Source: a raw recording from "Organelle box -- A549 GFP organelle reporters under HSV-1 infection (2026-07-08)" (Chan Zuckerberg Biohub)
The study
Live A549 human lung adenocarcinoma cells, each well carrying one GFP-tagged organelle marker, were left uninfected or infected with mCherry-tagged herpes simplex virus 1 (HSV-1) at MOI 3 and imaged on a spinning-disk confocal.

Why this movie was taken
It is one of 21 infected fields (wells B5, C5) filmed with this marker, alongside 14 uninfected control fields (wells A5, D5), in a collection of organelle reporters under infection. This field is in infected well C5; nobody chose it for what it shows. Top left: GFP-tagged ATP1B3, a plasma membrane marker, as a maximum projection that may not span the cells' whole depth. Top right: label-free phase, one plane. Bottom left: the virus's mCherry, which fills infected cells, one plane. Bottom right: Hoechst (DNA), one plane. Seven frames, at 0, 3, 6, 9, 12, 15 and 18 h after virus was added; 0.351 µm per pixel. Cells can move, divide or detach unseen between frames. Fluorescence is shown with gamma 0.7 and fixed contrast, and the brightest parts can saturate; bleaching, drift and focus are uncorrected. Fields of one well may overlap and are not independent replicates.

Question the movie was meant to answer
None is stated for this field; in general, do the ATP1B3 signal, cell shape, nuclei and viral mCherry change over 18 h after virus is added, and how do they compare with uninfected controls?

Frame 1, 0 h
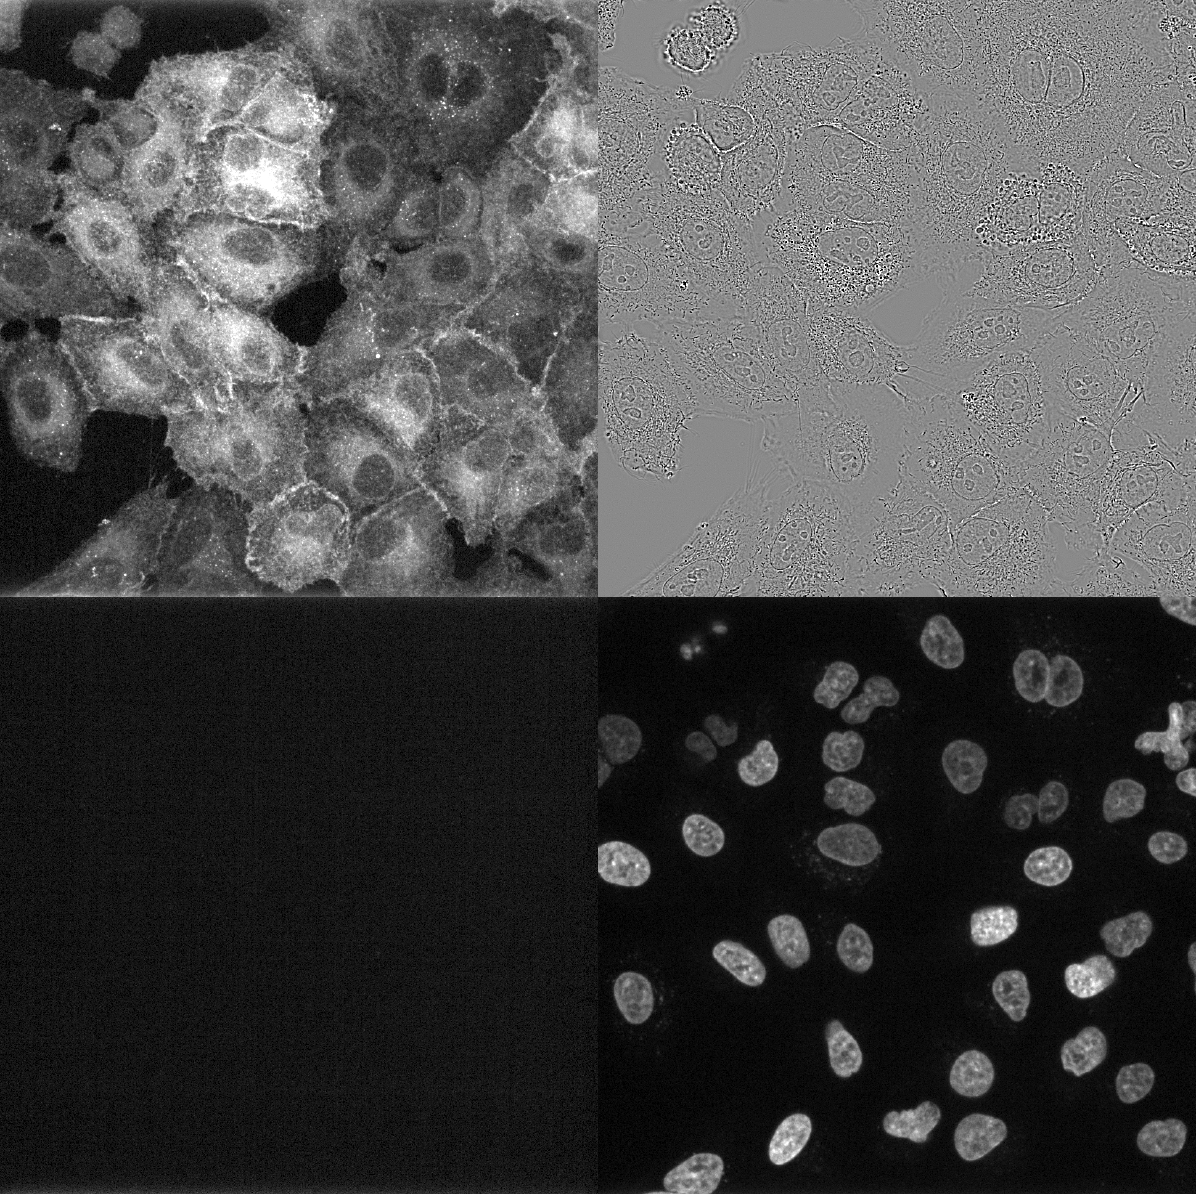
These A549 cells, lung epithelial tumour cells, form a nearly continuous, spread layer that shows no sign of viral expression yet. ATP1B3 is the β3 subunit of the Na⁺/K⁺-ATPase; from other work, β subunits are needed for the catalytic α subunit to be made and reach the surface (PMC11242325), where the pump maintains the ion gradients behind membrane potential and cell volume. Here ATP1B3-GFP outlines cell contacts and ruffled free edges, as expected for surface protein. Its haze around the nuclei and its puncta probably combine secretory and endosomal pools with membrane above and below the cell, which the projection cannot separate. Its level varies widely between neighbours, so each cell is best compared with itself.

HSV-1 is known to fuse with host membranes, deliver its genome to the nucleus, replicate there and redirect gene expression, membrane traffic and the cytoskeleton. The experiment probes how the surface marker, cell shape and nuclei respond. The viral mCherry is at background, which fits virus only just added but cannot exclude bound or entering particles. Most nuclei are oval or lobed with textured chromatin, and phase shows nucleoli. One pair of touching rounded cells in a gap has compact, bright DNA and knobbly edges. They are probably daughters finishing a division, because dividing cells in uninfected fields look the same, but early death would be hard to tell apart in one plane.

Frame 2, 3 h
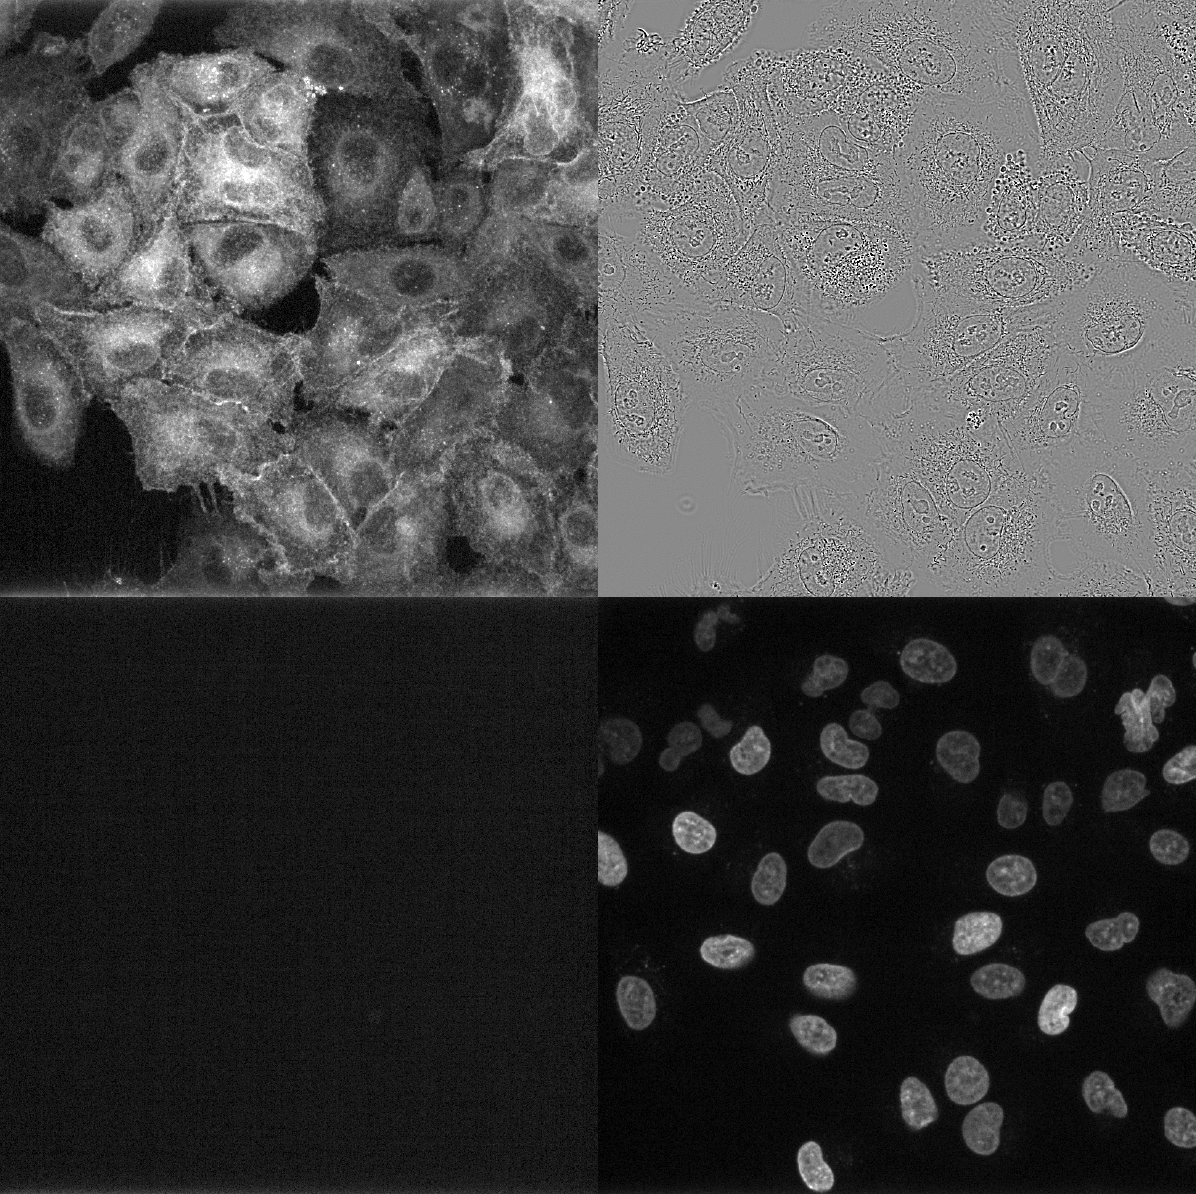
The layer is still mainly remodelling by cell movement, with no visible sign of viral expression. Cells have crawled and reshaped their contacts. At the large gap, cells along its lower edge have pulled back or moved off, and ATP1B3-positive threads, probably retraction fibres, trail into the widened space. Near there, the cell that had a strongly ruffled rim has probably shifted by several micrometres and lost its free edge, since a nucleus remains close to where its nucleus was and straighter ATP1B3-lined contacts now join it to its neighbours. The layer covers as much of the field as before, and uninfected A549 cells migrate and rearrange in the same way, so nothing here needs the virus.

The pump subunit keeps its surface, perinuclear and punctate pools; its slight dimming around the nuclei is no greater than in uninfected cells. Nuclei remain textured, with nucleoli, and mCherry stays at background. HSV-1 early genes are often active by 3 h in other work, but reporter synthesis and mCherry maturation could delay the signal.

Where the rounded pair sat, there is now a spread, elongated cell with a dim, lobed nucleus, a smaller piece of DNA next to it and debris close by. Daughters flattening after division would fit, though a neighbour could have moved in.

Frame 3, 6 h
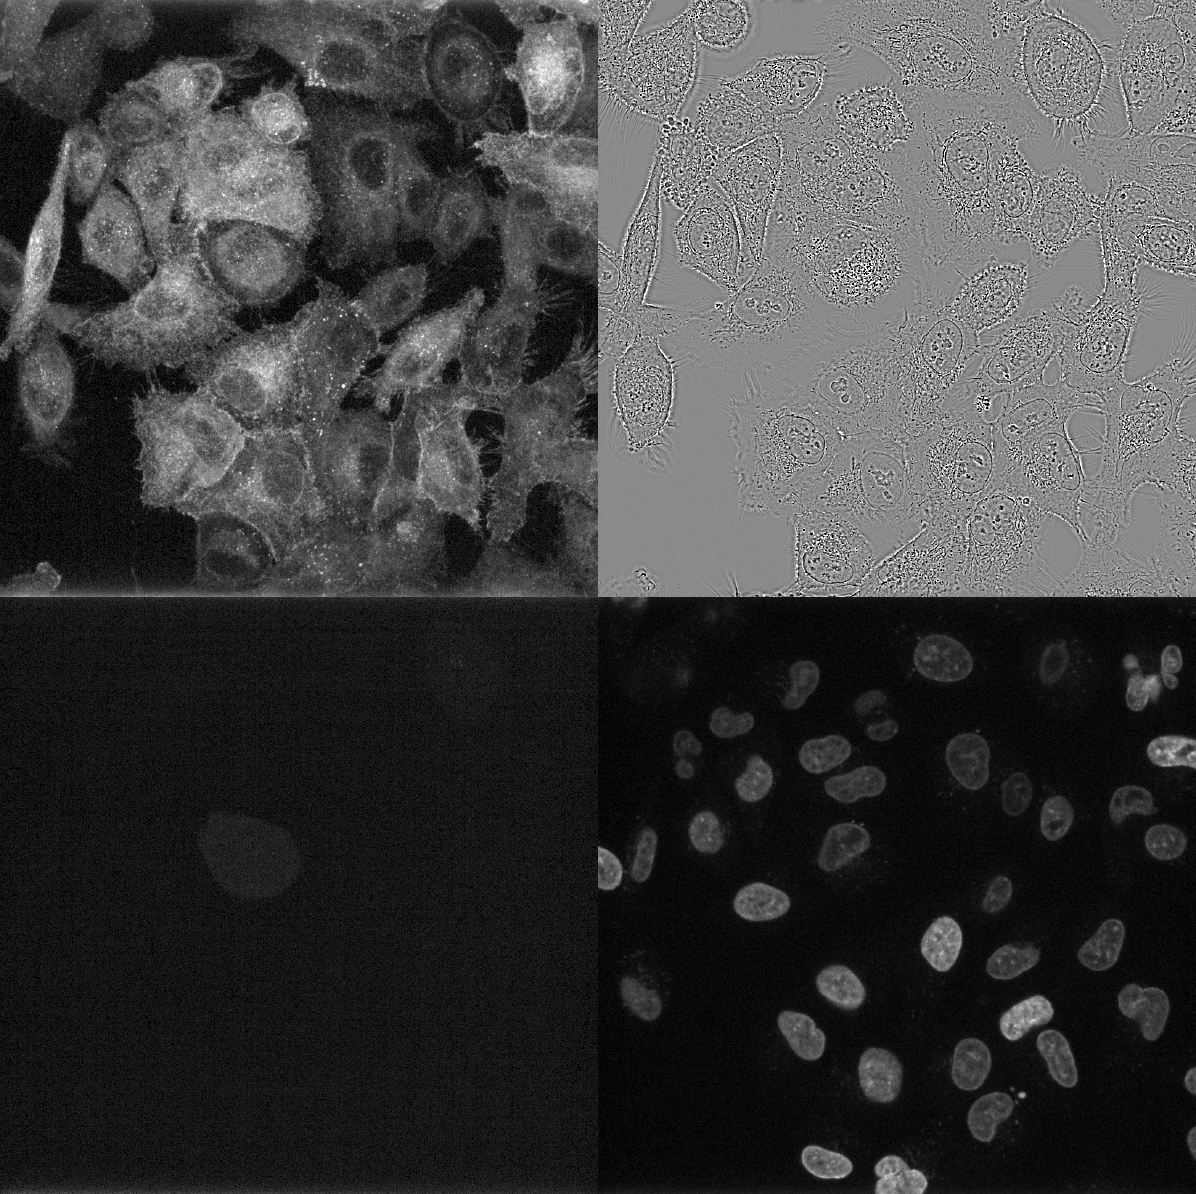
The first two cells have begun making detectable viral reporter. The domed cell below the bright ATP1B3 cluster has weak mCherry throughout its body, and a rounded cell near the top, with retraction fibres and a dim nucleus, has about half that signal, filling the cell's outline. Viral genes are therefore being expressed in both. Differences in virus dose, entry time or gene-expression onset could explain why other cells stay dark; in other work reporter onset varies by more than 3 h between cells infected together (PMC5671993).

The layer is meanwhile coming apart. Many cells have narrowed or rounded, opening gaps bridged by ATP1B3-lined threads, and one at the left is now a thin spindle. Uninfected fields hold or close their gaps over the same hours, while other infected fields open up too, so the retraction is associated with adding virus. It probably reflects weakened attachment; HSV-1-infected cells are known to round up, and viral proteins act at focal adhesions (PMC5215335). Most retracting cells lack mCherry, so they may be infected below detection or responding to infected neighbours.

ATP1B3 marks fewer continuous contacts and more distinct puncta in several cells, possibly endosomes carrying internalised pump, though lost junctions and changed cell height could contribute. Most nuclei remain textured.

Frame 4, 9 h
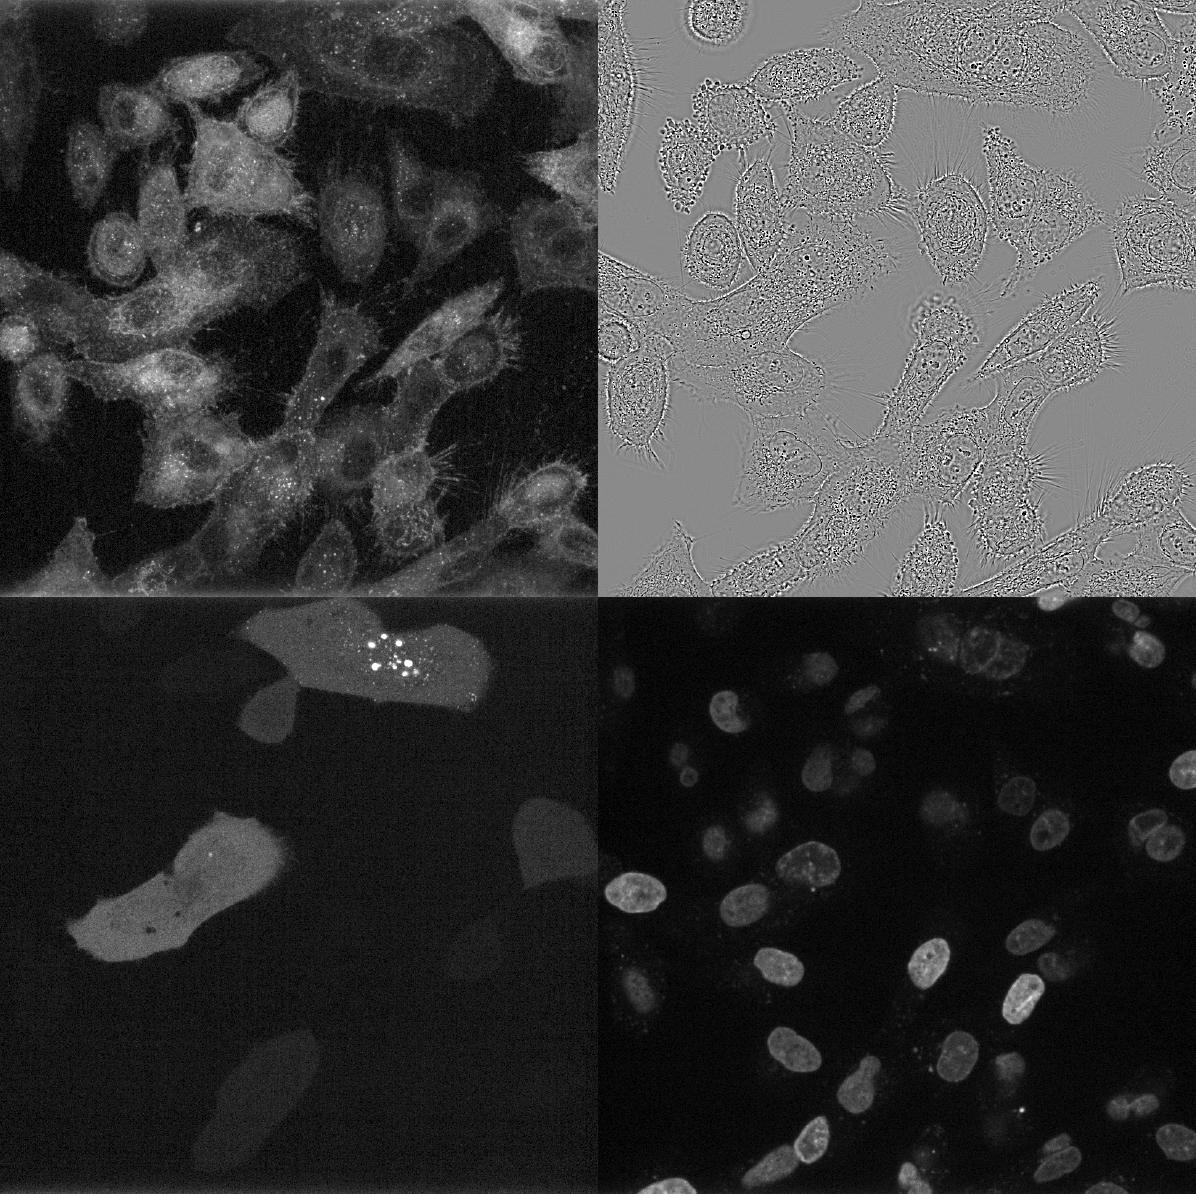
Viral gene expression has spread to several cells, and two of the brightest mCherry-positive bodies now look like fused cells. The domed cell that was positive at 6 h is now continuous with what was probably its lower neighbour: mCherry fills one elongated body with two nuclei, slightly weaker between them, and no ATP1B3-lined border separates them. The large positive body at the top holds three dim nuclei. It probably joins the rounded, already positive cell, which had paired nuclei at 0–3 h, to a spread neighbour with one nucleus, so only the third nucleus is new. HSV-1 glycoproteins can drive such fusion when they reach the surface, although 3 h gaps leave overlap possible. Its intense mCherry puncta near the nuclei could be aggregates, viral assemblies or lysosomal cargo.

At least five other cells are weakly to moderately positive, consistent with staggered expression.

Meanwhile the layer has separated further into narrowed cells trailing retraction fibres, and several at the upper left have knobbly, bleb-like edges. Many of these still lack detectable mCherry. ATP1B3 remains on edges, threads and puncta, and shows curled ridges in a few cells, probably folded surface membrane. Its perinuclear level is down to a little over half of the starting value, against about 80–85% in uninfected fields, and it is as low in dark cells as in positive ones. The pump subunit is therefore being lost, diluted or moved across the whole layer.

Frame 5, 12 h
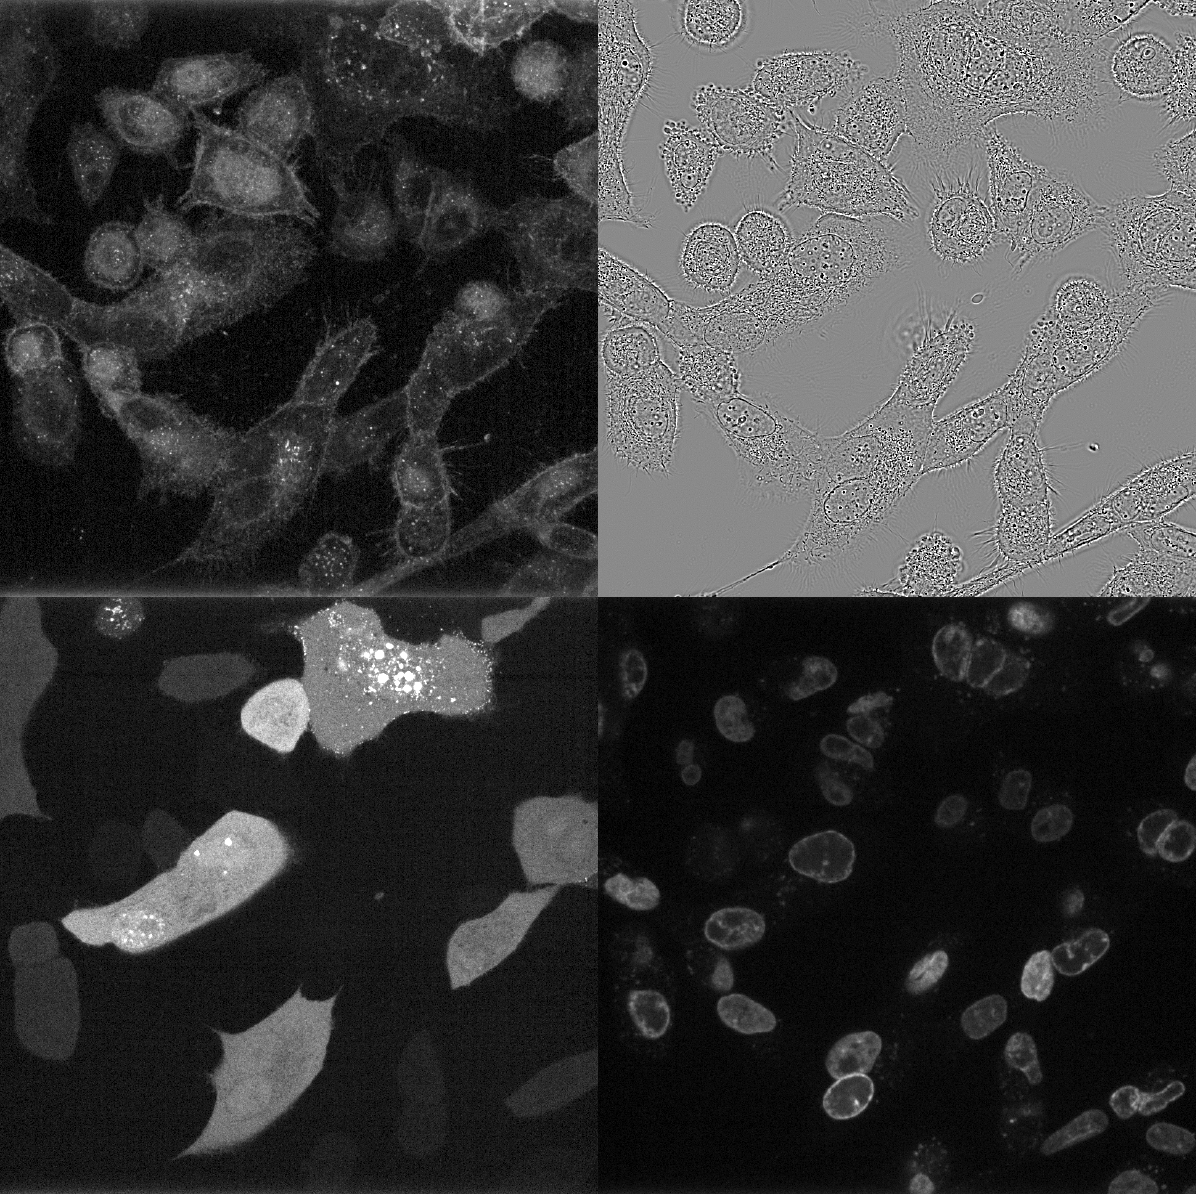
Viral gene expression now reaches well over a dozen cells at very different levels, as expected if infections start or progress unevenly. The persistent, evenly filled two-nucleus body supports fusion, and a second body with two touching nuclei, lower in the field, has brightened strongly. The small cell touching the upper multinucleate body has brightened sharply yet keeps a distinct mCherry level, so those two have not freely mixed cytoplasm.

In the upper body, mCherry puncta have multiplied and now also line its edges. Outward transport of viral particles or tagged cargo could do this, though local formation or particles stuck outside would look similar. The elongated body has gained puncta overlying its nuclei, but one plane cannot prove they are inside.

Several nuclei in strongly positive cells now show Hoechst concentrated at their rims. HSV-1 replication compartments are known to push host chromatin outward as they grow (PMC6832731), so this probably reflects viral DNA replication.

ATP1B3 has dimmed across the layer, leaving puncta in the fused bodies while some neighbours keep bright edges. Its perinuclear level is about 37% of the start, against 77–81% in uninfected fields, and is equal in mCherry-positive and dark cells. Bleaching explains little of this if imaging was the same; reduced synthesis, internalisation or flattening could contribute.

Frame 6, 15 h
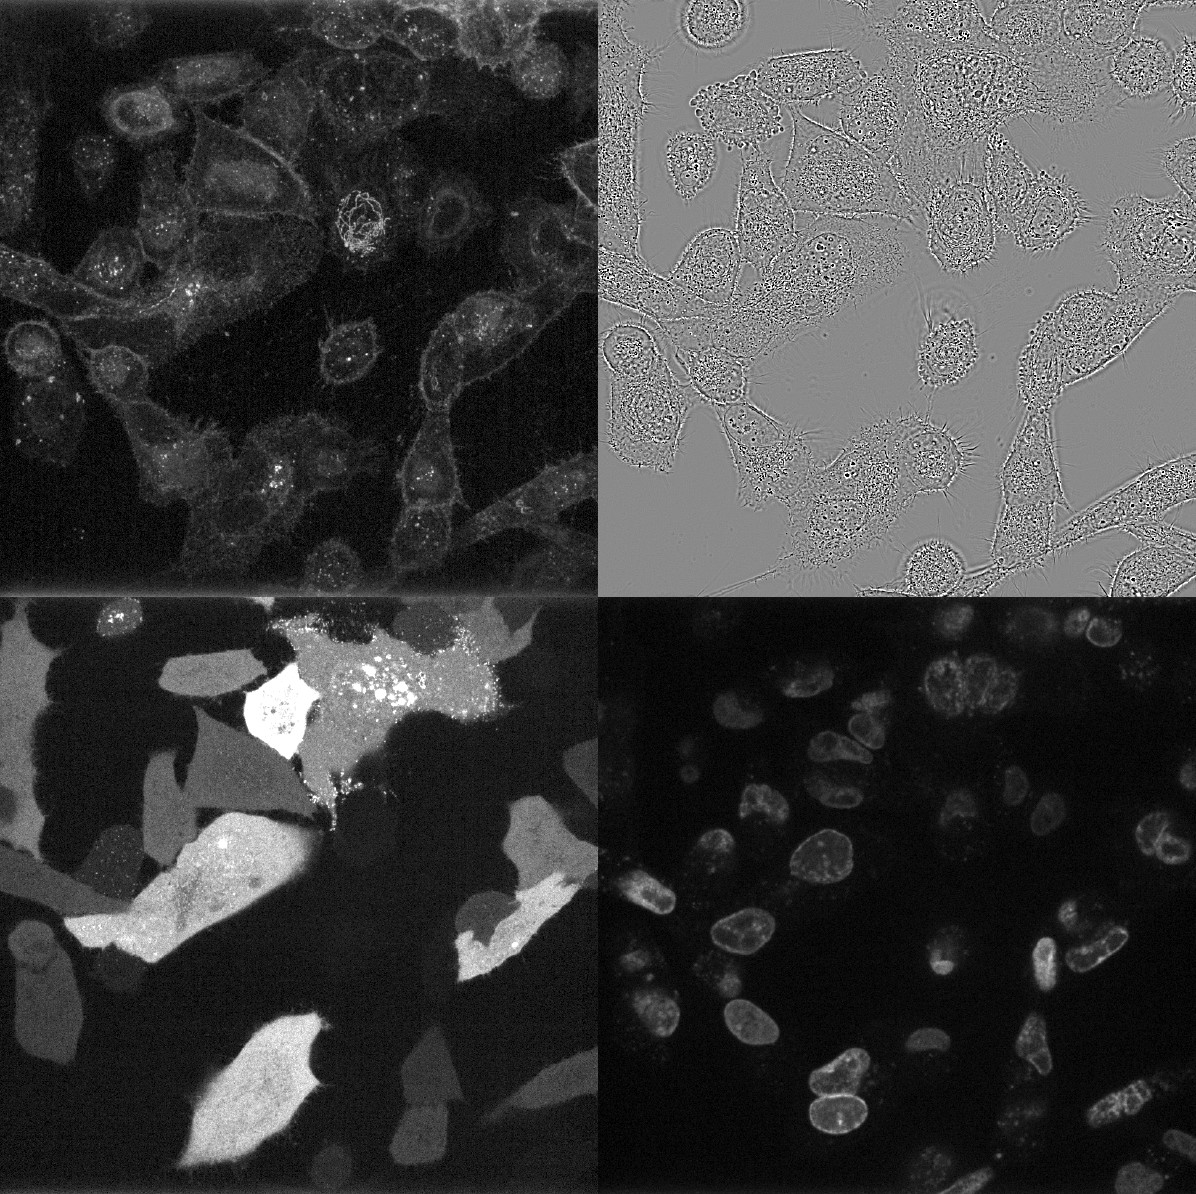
Viral gene expression is both deepening and recruiting new cells: the lower two-nucleus body and the small cell touching the upper fused body have brightened strongly, the elongated body more modestly, while the triangular ATP1B3-rich cell, barely above background at 12 h, has turned clearly mCherry-positive. These could be slower first infections or secondary spread.

The rounded pair beside the elongated fused body has flattened even as the weak mCherry both cells had at 12 h has risen. Rounding was therefore reversible there during viral expression, and the layer's earlier separation was not a one-way collapse; its covered area has held steady since 12 h.

The upper body has extended a process, with mCherry puncta scattered along and beyond its edge and over a reporter-dark neighbour above. Exported virus or tagged cargo held on the surface or fibres would fit. In the elongated body, the cluster over the lower nucleus has dispersed or left the plane, arguing against one fixed nuclear aggregate.

ATP1B3 has faded from the triangular cell's interior but still lines its edges, perhaps because less is being made, though flattening could contribute. One barely mCherry-positive cell bears bright curled ATP1B3 ridges, so such membrane folding does not require strong reporter expression.

